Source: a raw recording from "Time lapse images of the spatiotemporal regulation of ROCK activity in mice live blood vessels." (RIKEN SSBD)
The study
Subcutaneous arterioles of living mice were imaged by two-photon microscopy before and after focal laser ablation. The collection covers FRET biosensors for ROCK, ERK or PKA, a smooth muscle calcium sensor, and mice given different drugs or PBS.

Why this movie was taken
It is one of several atropine recordings, alongside control and hexamethonium ones. Atropine blocks muscarinic receptors; it was presumably given before recording, dose unknown. Grey is tissue fluorescence, the sum of two near-identical emission channels, probably a widely expressed FRET biosensor (label not recorded). It shows structure, not enzyme activity, and is not specific to smooth muscle. One panel, one optical plane, 186 x 74 µm, 0.290 µm/pixel; 111 frames 1.26 s apart, 0 to 138 s. Frames 1-25 are baseline; frames 26-36 are black, with no images. Ablation is inferred to fall in this pause, exact moment unknown; imaging resumes at frame 37 (45 s). The saved target, presumably the ablation site, is 52% across and 62% down. Frames are means of two raw frames, smoothed, gamma 0.7, without motion or focus correction; focus or stage may shift. Oblique streaks in the lumen are probably moving blood cells.

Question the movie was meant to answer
With atropine given, does the arteriole change after focal laser ablation and, if so, where and for how long?

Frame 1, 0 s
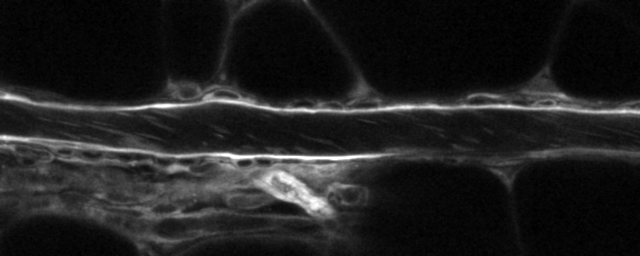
A small subcutaneous arteriole runs lengthwise through fat. Endothelium lines its lumen, and in arterioles generally, smooth muscle wraps around that lining and sets the calibre. Smooth muscle contracts when calcium activates myosin light-chain kinase, and ROCK sustains the contraction by restraining myosin phosphatase. Sympathetic nerves, endothelial signals and blood pressure adjust this tone.

Here the two walls appear as thin, bright lines, about 11 µm apart at the narrowest stretch near the left end and about 16 µm at the widest, left of centre. Small, dark-centred profiles lie against their outer side; they may be smooth muscle cells cut across or the nuclei of mural or perivascular cells, since this label cannot identify them. Adipocytes crowd the vessel, their lipid dark and their cytoplasm pressed into thin rims. A connective-tissue bed lies along one side and contains a strongly fluorescent, elongated cell of unknown type.

The arteriole is open and probably perfused, because oblique streaks, likely moving blood cells, fill the lumen. Its width varies only gently, with no local constriction, so this is the uninjured resting state, with muscarinic receptors presumably blocked.

The planned injury lies on the wall bordering the connective-tissue bed, near the bright cell. If the vessel still constricts, muscarinic acetylcholine signalling is probably not essential; a weak response would need the control recordings to interpret.

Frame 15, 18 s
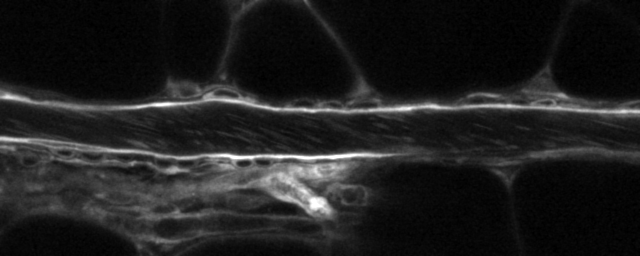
The arteriole holds a steady resting tone over these 18 s: both walls keep their course and spacing, about 14 µm apart beside the planned injury site, with no local narrowing or dilation. Its smooth muscle is therefore probably balancing contractile drive, from calcium and ROCK, against relaxing signals from the endothelium. No vasomotion, the slow rhythmic calibre change some arterioles show, is visible, although this window could miss a slow cycle. Blood probably keeps flowing, because the streaks in the lumen differ at every time point; their changing number does not measure flow speed.

The strongly fluorescent perivascular cell shows no lasting response. The bright spot at its far end comes and goes as neighbouring cell outlines sharpen and blur, so the tissue is probably moving slightly through the focal plane, perhaps with breathing, rather than the cell signalling. Against this stable wall, a sustained calibre change after ablation would stand out.

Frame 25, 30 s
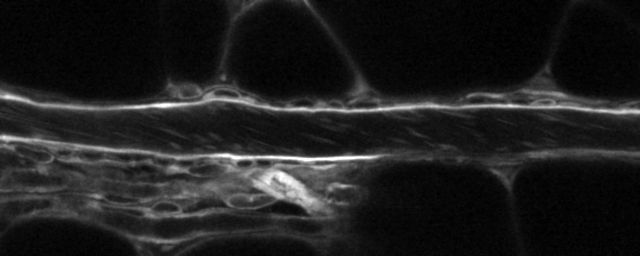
The arteriole reaches the end of its baseline with its resting tone unchanged: the walls beside the planned injury site are still about 14 µm apart, and no segment has narrowed or widened. Smooth muscle drive and endothelial relaxation therefore appear balanced over the whole 30 s, with muscarinic receptors presumably blocked. The lumen streaks keep changing, so blood is probably still flowing.

The connective-tissue bed changes again at the end. Between 28 and 30 s, crisp oval and elongated cell outlines appear, while the strongly fluorescent cell loses its bright tip and the ring-shaped profile beside it changes. Almost the same view came and went at 11 s, with weaker swings between. So many cells changing together, fast and reversibly, points to tissue moving repeatedly through the focal plane, perhaps with breathing, rather than to signalling or cell migration. A tube cut near its widest plane changes little in apparent width with such a small shift, which could explain the steady walls. After ablation, altered bed cells alone would be weak evidence of injury; a lasting local wall change would be stronger.

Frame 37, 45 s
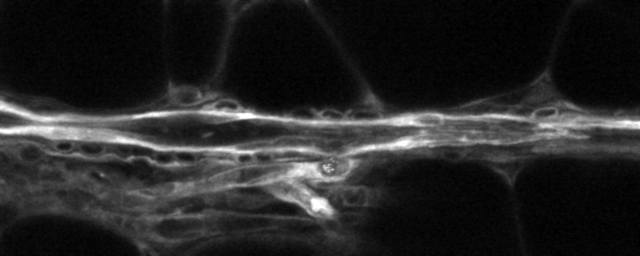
The arteriole has constricted strongly during the unimaged gap, so blocking muscarinic receptors, if effective, has not prevented the response. The walls now lie about 9 µm apart beside the injury instead of 14, about 7-8 µm just to its right, and nearly meet toward both ends of the field; the widest pocket left, to the left of the injury, has fallen from about 16 to 11 µm. The constriction therefore spreads well beyond the lesion. Both walls move inward and look thicker, while lengthwise lines in the narrow segment probably mark a folded lining. Adipocyte junctions stay nearly in place, so a focus shift alone is unlikely to explain this.

The lesion is probably the new round body, only about 5 µm across and filled with bright grains, against the outer wall at the target, where the wall is notched and dim; similar grainy round marks appear at the target in other recordings of this set. Damaged cells probably triggered calcium-driven smooth muscle contraction through released ATP, electrical spread or sympathetic nerves; these frames cannot separate them. The lumen's many streaks are mostly gone, suggesting reduced blood flow.

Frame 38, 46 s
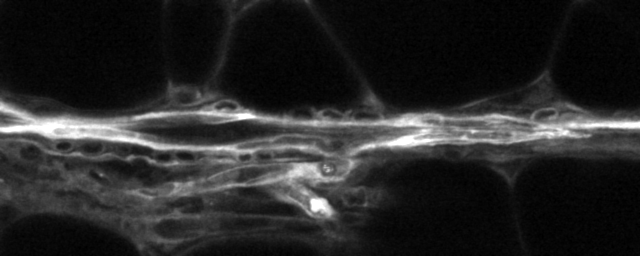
The arteriole is still constricting, and most visibly far from the injury. About 80 µm from the lesion, toward the left end, a remaining slit roughly 1.5-2 µm wide disappears within one frame and the two walls meet in a bright, thick band. The neighbouring dark-centred profiles and adipocyte rims barely move, which favours active wall contraction over a focus shift, although one optical plane cannot prove complete closure. Just beyond this pinch, a narrow wedge of lumen still opens toward the field edge.

Smooth muscle there may have received a signal conducted along the wall: in rat mesenteric arteries, calcium waves spread through smooth muscle gap junctions at 0.16-3 mm/s, depending on the stimulus [PMC6169741], fast enough to cross 80 µm within a second. Nerves could do the same. Diffusing ATP is not excluded, because the injury may be up to 15 s old and this stretch was already nearly shut at 45 s. In the right segment, the lengthwise lines crowd together, consistent with further folding of the lining.

The segment beside and left of the lesion narrows only slightly. Its muscle may be contracting less, or blood-plasma fluid may be trapped between the tight segments. The last clear streak there is gone, consistent with little or no flow.

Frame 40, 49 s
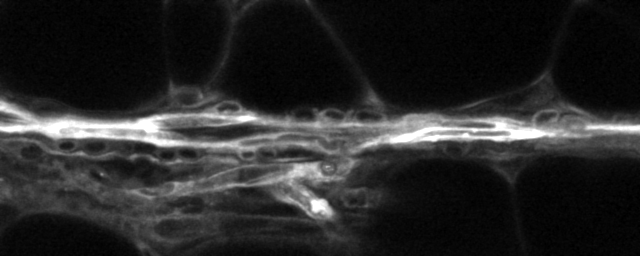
The constriction is now closing the open pocket left of the lesion. The closed stretch at the pocket's far end advances roughly 8-10 µm toward the injury in about 2.5 s, while the clear lumen narrows from about 6 to 4 µm. The outer wall lines approach each other less than this, and pale tissue bulges inward between them. The wall is therefore probably thickening as smooth muscle shortens and the lining is pushed in and folded.

This weakens my earlier suggestion that this segment stays open because its muscle contracts less; slower contraction, or trapped fluid now escaping, fits better. Next to the lesion, the lumen is hazy and its edges are hard to judge.

In the right segment, the many fine lines become a few thick bands with narrow slits between them. The lining may be packing more tightly, but nearby cell profiles also change, so a small focus shift may contribute. The round lesion body stays in place, and no relaxation is visible.

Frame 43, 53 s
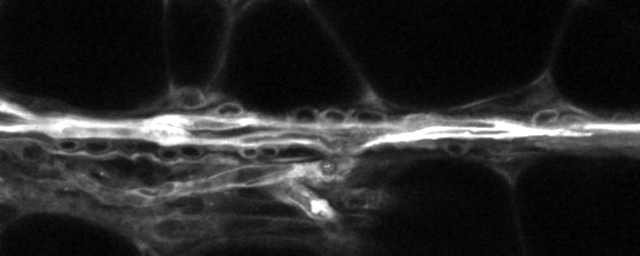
The arteriole is still closing down left of the lesion, but more slowly. The closed stretch at the pocket's far end advances roughly another 7 µm toward the injury in about 4 s, and the remaining clear lumen thins from about 4 to 2.5 µm. The wall's outer edges there also draw together by about 2 µm, so the smooth muscle is still shortening as the lining packs inward; it has not yet reached its limit. Fine oblique lines in the newly closed stretch probably mark crowded folds of the lining, though cells squeezed into the lumen could look similar. Calcium and ROCK probably drive and hold this force, though this label can show neither.

In the right segment, the slits between the bands narrow further, without reopening. Beside the lesion, the wall stays dim and hazy, dipping toward the round body, perhaps because injured muscle cannot contract normally. Adipocyte rims and neighbouring profiles stay nearly in place, arguing against a large focus shift.

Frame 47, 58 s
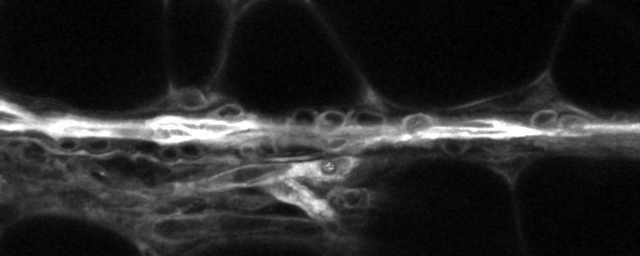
The arteriole finishes closing nearly all of the pocket left of the lesion, and the closure is slowing. The last clear slit thins from about 2 µm to well under 1 µm. Its far end retreats about 6 µm toward the injury in the first second or so, then only about 5 µm over the next 4 s. Walls meeting progressively from one end fit smooth muscle nearing its shortening limit, with the folded lining probably filling the remaining space. The right segment stays tight and shows no reopening.

Near the lesion, constriction is now hard to judge. The strongly fluorescent cell fades and returns, the round body blurs and reappears, and by 58 s the profiles along the lower wall dim together, so the plane has probably shifted. The uniform grey wall there may be a grazing section rather than a closed lumen. The grainy body also appears embedded in the end of the bright perivascular cell, so the ablation may have damaged that cell as well as the wall.

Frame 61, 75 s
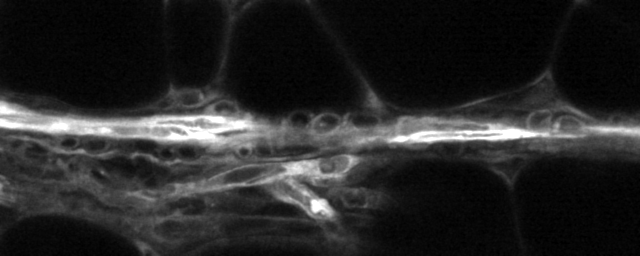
The arteriole moves from closing to holding: left of the lesion and in the right segment, the lining stays packed and no open lumen returns in these 17 s. In smooth muscle generally, calcium starts the shortening, and ROCK then helps maintain force by restraining myosin phosphatase. That probably applies here, though this structural signal shows neither. Muscarinic input, if blocked, is therefore not essential for the response to last this long.

The hold may not be fully steady. From about 60 s, the outer edges of the packed wall creep apart, by about 1.5-2 µm some 35-40 µm from the lesion on either side, while the farther stretches change little or keep thinning. The last slit left of the lesion also reopens to roughly 1.5-2 µm by 66-68 s and persists, slightly thinner, at 75 s. Smooth muscle there may already be yielding a little. A round profile on the right segment's upper wall blurs out as other nearby profiles change, so tissue drifting through the plane may contribute.

The round body loses most of its bright grains but keeps its rim, lying against a larger, pale oval profile in the end of the strongly fluorescent cell. The oval may be that cell's nucleus; the round body remains the likely ablation mark. Beside it, the uniform grey wall still conceals whether any lumen remains.

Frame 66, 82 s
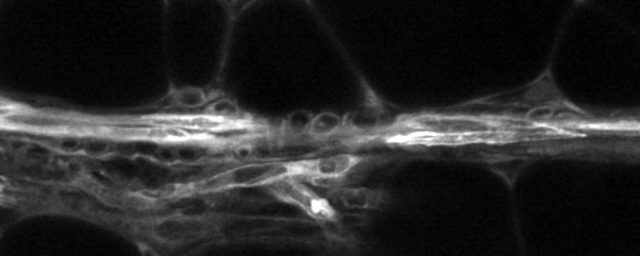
The arteriole's grip is probably loosening, and its folded lining now begins to come apart, most abruptly in the right segment. Until 78 s the lining there stays packed in a narrow, tapering band; at 79 s it fans into separate lines, and midway along the segment the packed tissue broadens from about 3 to nearly 7 µm in that one step, and to about 9 µm by 82 s. The round profiles on the upper wall flatten or fade as the bundle expands toward them, while adipocyte junctions stay put, so a local change is likelier than a wholesale focus shift, though a small tilt could contribute.

So abrupt a change suggests smooth muscle force falling just enough for blood pressure to push the folds apart, rather than smooth relaxation alone. Left of the lesion, the change is more gradual: the packed band widens by a further 1-1.5 µm between 75 and 82 s, then dims and separates into parallel lines at 80-82 s. Neither segment yet has a clear open lumen or blood streaks, so renewed flow is not established. Beside the lesion, the uniform grey wall is unchanged.

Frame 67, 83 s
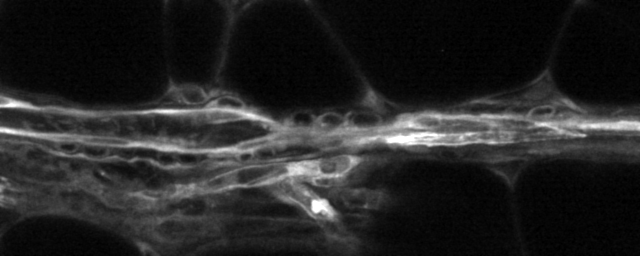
The arteriole's left segment snaps open within a single 1.26 s step, about 38 s after imaging resumed. Its packed, folded lining parts into two smooth walls about 11-12 µm apart, still well short of the resting 15-16 µm there. Smooth muscle rarely relaxes this fast, so contractile force had probably been falling already, as the slow widening of the packed band suggests, until blood pressure exceeded what held the walls shut. A flooded lumen also needs less pressure to stay open, which favours sudden opening. The wall's outer edges move outward, and the adjoining dark-centred profiles flatten or shift away while adipocyte junctions stay put, supporting real distension over a focus shift.

Faint marks inside suggest returning blood, but not through-flow: the lumen tapers shut about 15-20 µm before the lesion, and the right segment, though its folds keep spreading, has no clear lumen. The earlier, more abrupt fanning there therefore did not predict where the lumen would open first. The lasting closure near the lesion may reflect stronger local contraction or injury, although the hazy wall there limits that reading.

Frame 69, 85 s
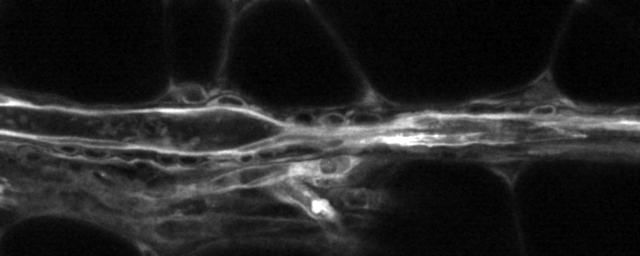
The arteriole's left segment keeps filling, but the sudden opening is now slowing. Between 83 and 85 s its lumen widens from about 11 to 13 µm near the closed end, roughly four-fifths of its resting 16 µm there. A fold hanging from the upper wall flattens away, leaving both walls smooth. Pressure is probably stretching out the last creases in the lining while the smooth muscle still holds part of its tone.

The tapered end advances only about 2-3 µm toward the lesion, mostly in the first step, then nearly stops. Short, irregular profiles, probably blood cells, gather farther left, while the tip stays nearly empty. This suggests a dead-end pocket refilled from the left, with cells moving slowly or swirling rather than passing through.

The segment beside the lesion remains shut. In the right segment, the bright packed folds dim and spread slightly, but no clear lumen forms. Relaxation is therefore patchy along the vessel, with closure persisting nearest the injury.

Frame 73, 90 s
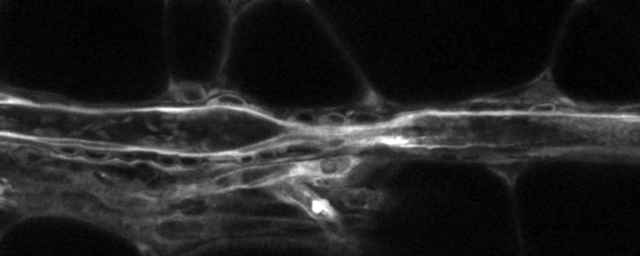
The arteriole's right segment now reopens, but stepwise rather than in one snap. From 79 s onward its packed, folded lining has dimmed and spread over about 11 s, and by 90 s a dark lumen separates the upper wall from a thin lower lining, about 9 µm apart. Toward the field edge, the upper wall moves outward by about 2 µm and the ring-shaped profile against it flattens, while adipocyte junctions hold still, so this is probably distension rather than a focus shift. A gradual loss of smooth muscle force would fit; without the full blood pressure that had just burst into the left segment, this side may have had less to push it open at once.

No clear blood cells appear in the new lumen, and grey material still fills it toward the right field edge. It may be filling with plasma from beyond the field, or by seepage past the lesion. On the left, distinct cells rearrange and the lumen creeps wider, but the tip stays blind, suggesting little through-flow. The remaining closure, roughly 35-40 µm long, spans the lesion. The longest-lasting constriction is therefore local, whether from sustained contraction or damaged, swollen wall.

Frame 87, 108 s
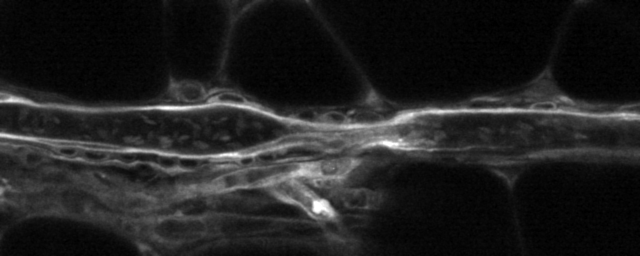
The arteriole now settles into a split state: both flanks keep relaxing slowly while the stretch across the lesion remains shut. The left lumen creeps from about 13.5 to 14.5 µm and the right from about 9 to 11 µm, so smooth muscle tone is still draining away there. About 35 µm of packed wall still separates them, and the upper wall remains drawn inward, which fits persistent local contraction, although injured, swollen tissue could also hold it closed.

Blood cells increasingly populate the left pocket, reaching near its blind tip by about 95 s. They appear as separate, variously oriented ovals rather than the baseline streaks, and they rearrange between frames, suggesting slow swirling instead of brisk through-flow. On the right, cell-like profiles first show near the field edge at 92-93 s, as the grey material there recedes, then farther in. That side is therefore probably refilling backward from beyond the field, though seepage through the closure cannot be excluded.

A grey wedge occupies the left tip at about 97-102 s but largely clears by 108 s; it may be packed cells or wall tissue crossing the plane. At the closure's right end, small rounded bodies collect by 107-108 s. They could be blood cells stalling there or the start of a platelet plug.

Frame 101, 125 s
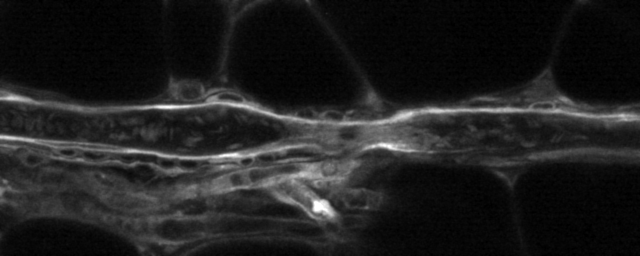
The arteriole's last closed stretch, across the lesion, is probably beginning to loosen. Until 117 s its lining stays packed in parallel folds. At 119 s these start to spread, by 123 s they give way to smooth grey material with a faint dark patch, and by 125 s a distinct dark gap about 5 × 3 µm lies inside it. The upper wall's outer line moves outward by no more than about 1 µm, so this is mainly unfolding of the lining rather than full distension like that of the flanks.

The gap may be a small pocket of plasma where the smooth muscle is yielding. The grey material could be a grazed wall, swollen lining or a soft plug of platelets and blood cells; this label cannot tell. A small focus shift may contribute, though the adipocyte junctions hold still.

No continuous channel joins the flanks, which are still widening slowly, to about 15 µm on the left, close to rest, and 11-12 µm on the right. Blood cells are now distinct on the right as well, without aligned streaks on either side, so it has refilled with blood but brisk through-flow is not yet restored.

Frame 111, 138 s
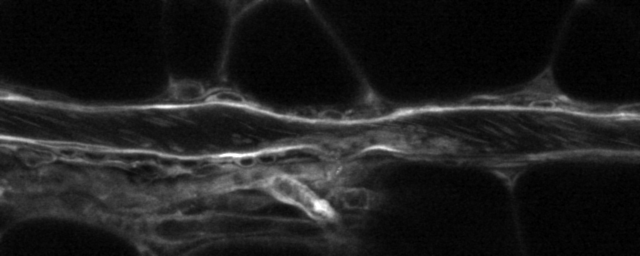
The arteriole restores flow past the lesion, about 83 s after imaging resumed. At 128 s oblique streaks replace the separately visible blood cells in both flanks at once, slanting the same way as before injury, so cells probably move fast again in the original direction, perhaps first through a channel outside this plane. By 132-134 s a dark passage about 3-4 µm wide along the upper wall joins the two lumens, and it remains at 138 s, partly hazy. The small gap seen at 125 s had vanished by 128 s, so it was not a stable opening. Both flanks are now within about 2 µm of their resting width.

At the lesion the upper wall stays drawn inward by about 3 µm, so the smooth muscle has probably yielded only partly. Lumpy material remains against the injured side and extends to the right. Its rounded texture and shifting outline as flow returns favour a wall-attached plug of platelets and blood cells over swollen wall, though this label cannot identify it. Similar clumps stick to the wall at the target in another atropine recording and in a control, so such a plug probably does not depend on the drug. Bed cells change by 138 s, suggesting a small focus shift.

With muscarinic receptors presumably blocked, constriction was thus widespread but transient, lasting longest at the lesion. Atropine's effect on duration needs more control recordings.

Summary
Smooth muscle sets an arteriole's calibre: calcium starts contraction, ROCK helps sustain it, and blood pressure opposes it. From 0 to 30 s this arteriole held a steady lumen, 11-16 µm wide along its length and about 14 µm at the target, with streaking blood cells. By 45 s, after the unimaged gap, it had constricted along the whole field. The pocket left of the lesion kept closing until about 58 s, as the outer wall drew in and the lining probably folded to fill the space. The flanks stayed packed until about 78 s, although the wall within about 40 µm of the lesion crept outward from about 60 s. The left segment then snapped open at 83 s, fitting a gradual loss of muscle force followed by sudden distension under pressure; the right unfolded in steps from 79 to about 90 s. Both flanks kept widening slowly toward rest. About 35 µm across the lesion stayed closed while blood cells drifted in the left pocket and entered the right, probably from beyond the field. Fast streaks returned to both flanks at 128 s, in the original direction, and a passage 3-4 µm wide joined them by 132-134 s. At 138 s the lesion segment remained narrowed, partly filled by lumpy material on its injured side.

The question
Yes: with atropine presumably given, the arteriole constricted after ablation, across the whole 186 µm field and longest at the lesion. Compare 0-30 s with 45-46 s for onset, 75 s for the hold, 79-90 s for reopening, and 128-138 s for the return of flow and the rejoined lumen. Counted from 45 s, flank closure lasted about 38 s on the left and 34-45 s on the right; streaming returned after about 83 s, and a visible channel past the lesion after nearly 90 s. True durations are up to about 15 s longer, because onset was not imaged. The movie answers clearly whether and where, but only partly how long: the lesion had not recovered at the end. Two control recordings differ widely, one narrowing little and the other closing and then reopening over tens of seconds, so atropine's effect cannot be judged without more vessels and confirmed receptor block.

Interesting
1. The left flank opened within 1.26 s after its packed wall had been creeping outward for about 20 s, while the right unfolded over about 11 s. This could reflect a critical pressure threshold on the side that received arterial pressure first, with slower backfilling on the other. Moderately sure of the contrast, less of the cause; drift contributes little at 83 s. Test with calcium or ROCK sensors alongside faster volumetric imaging, varying blood pressure.

2. At 132-138 s the lower wall's bright line is interrupted at the target, as it was from 45 s, with lumpy material lying inside the gap and extending right, probably downstream. This could be a haemostatic plug sealing a wall breach, so plug and constriction may together have held the segment shut. Clumps at the target in another atropine recording and a control support a plug; a breach is less certain, since the plane may have shifted. Test with platelet and fibrin labels, a plasma dye to detect leakage, and platelet depletion.

3. Closure reached about 80 µm from the lesion, yet remote segments reopened first. A conducted or neural signal, or diffusing ATP, may drive the spread, with local injury prolonging closure. Confident of the pattern, unsure of the cause. Test with calcium imaging during ablation, gap-junction, nerve or ATP-receptor block, and ablation beside rather than on the wall.

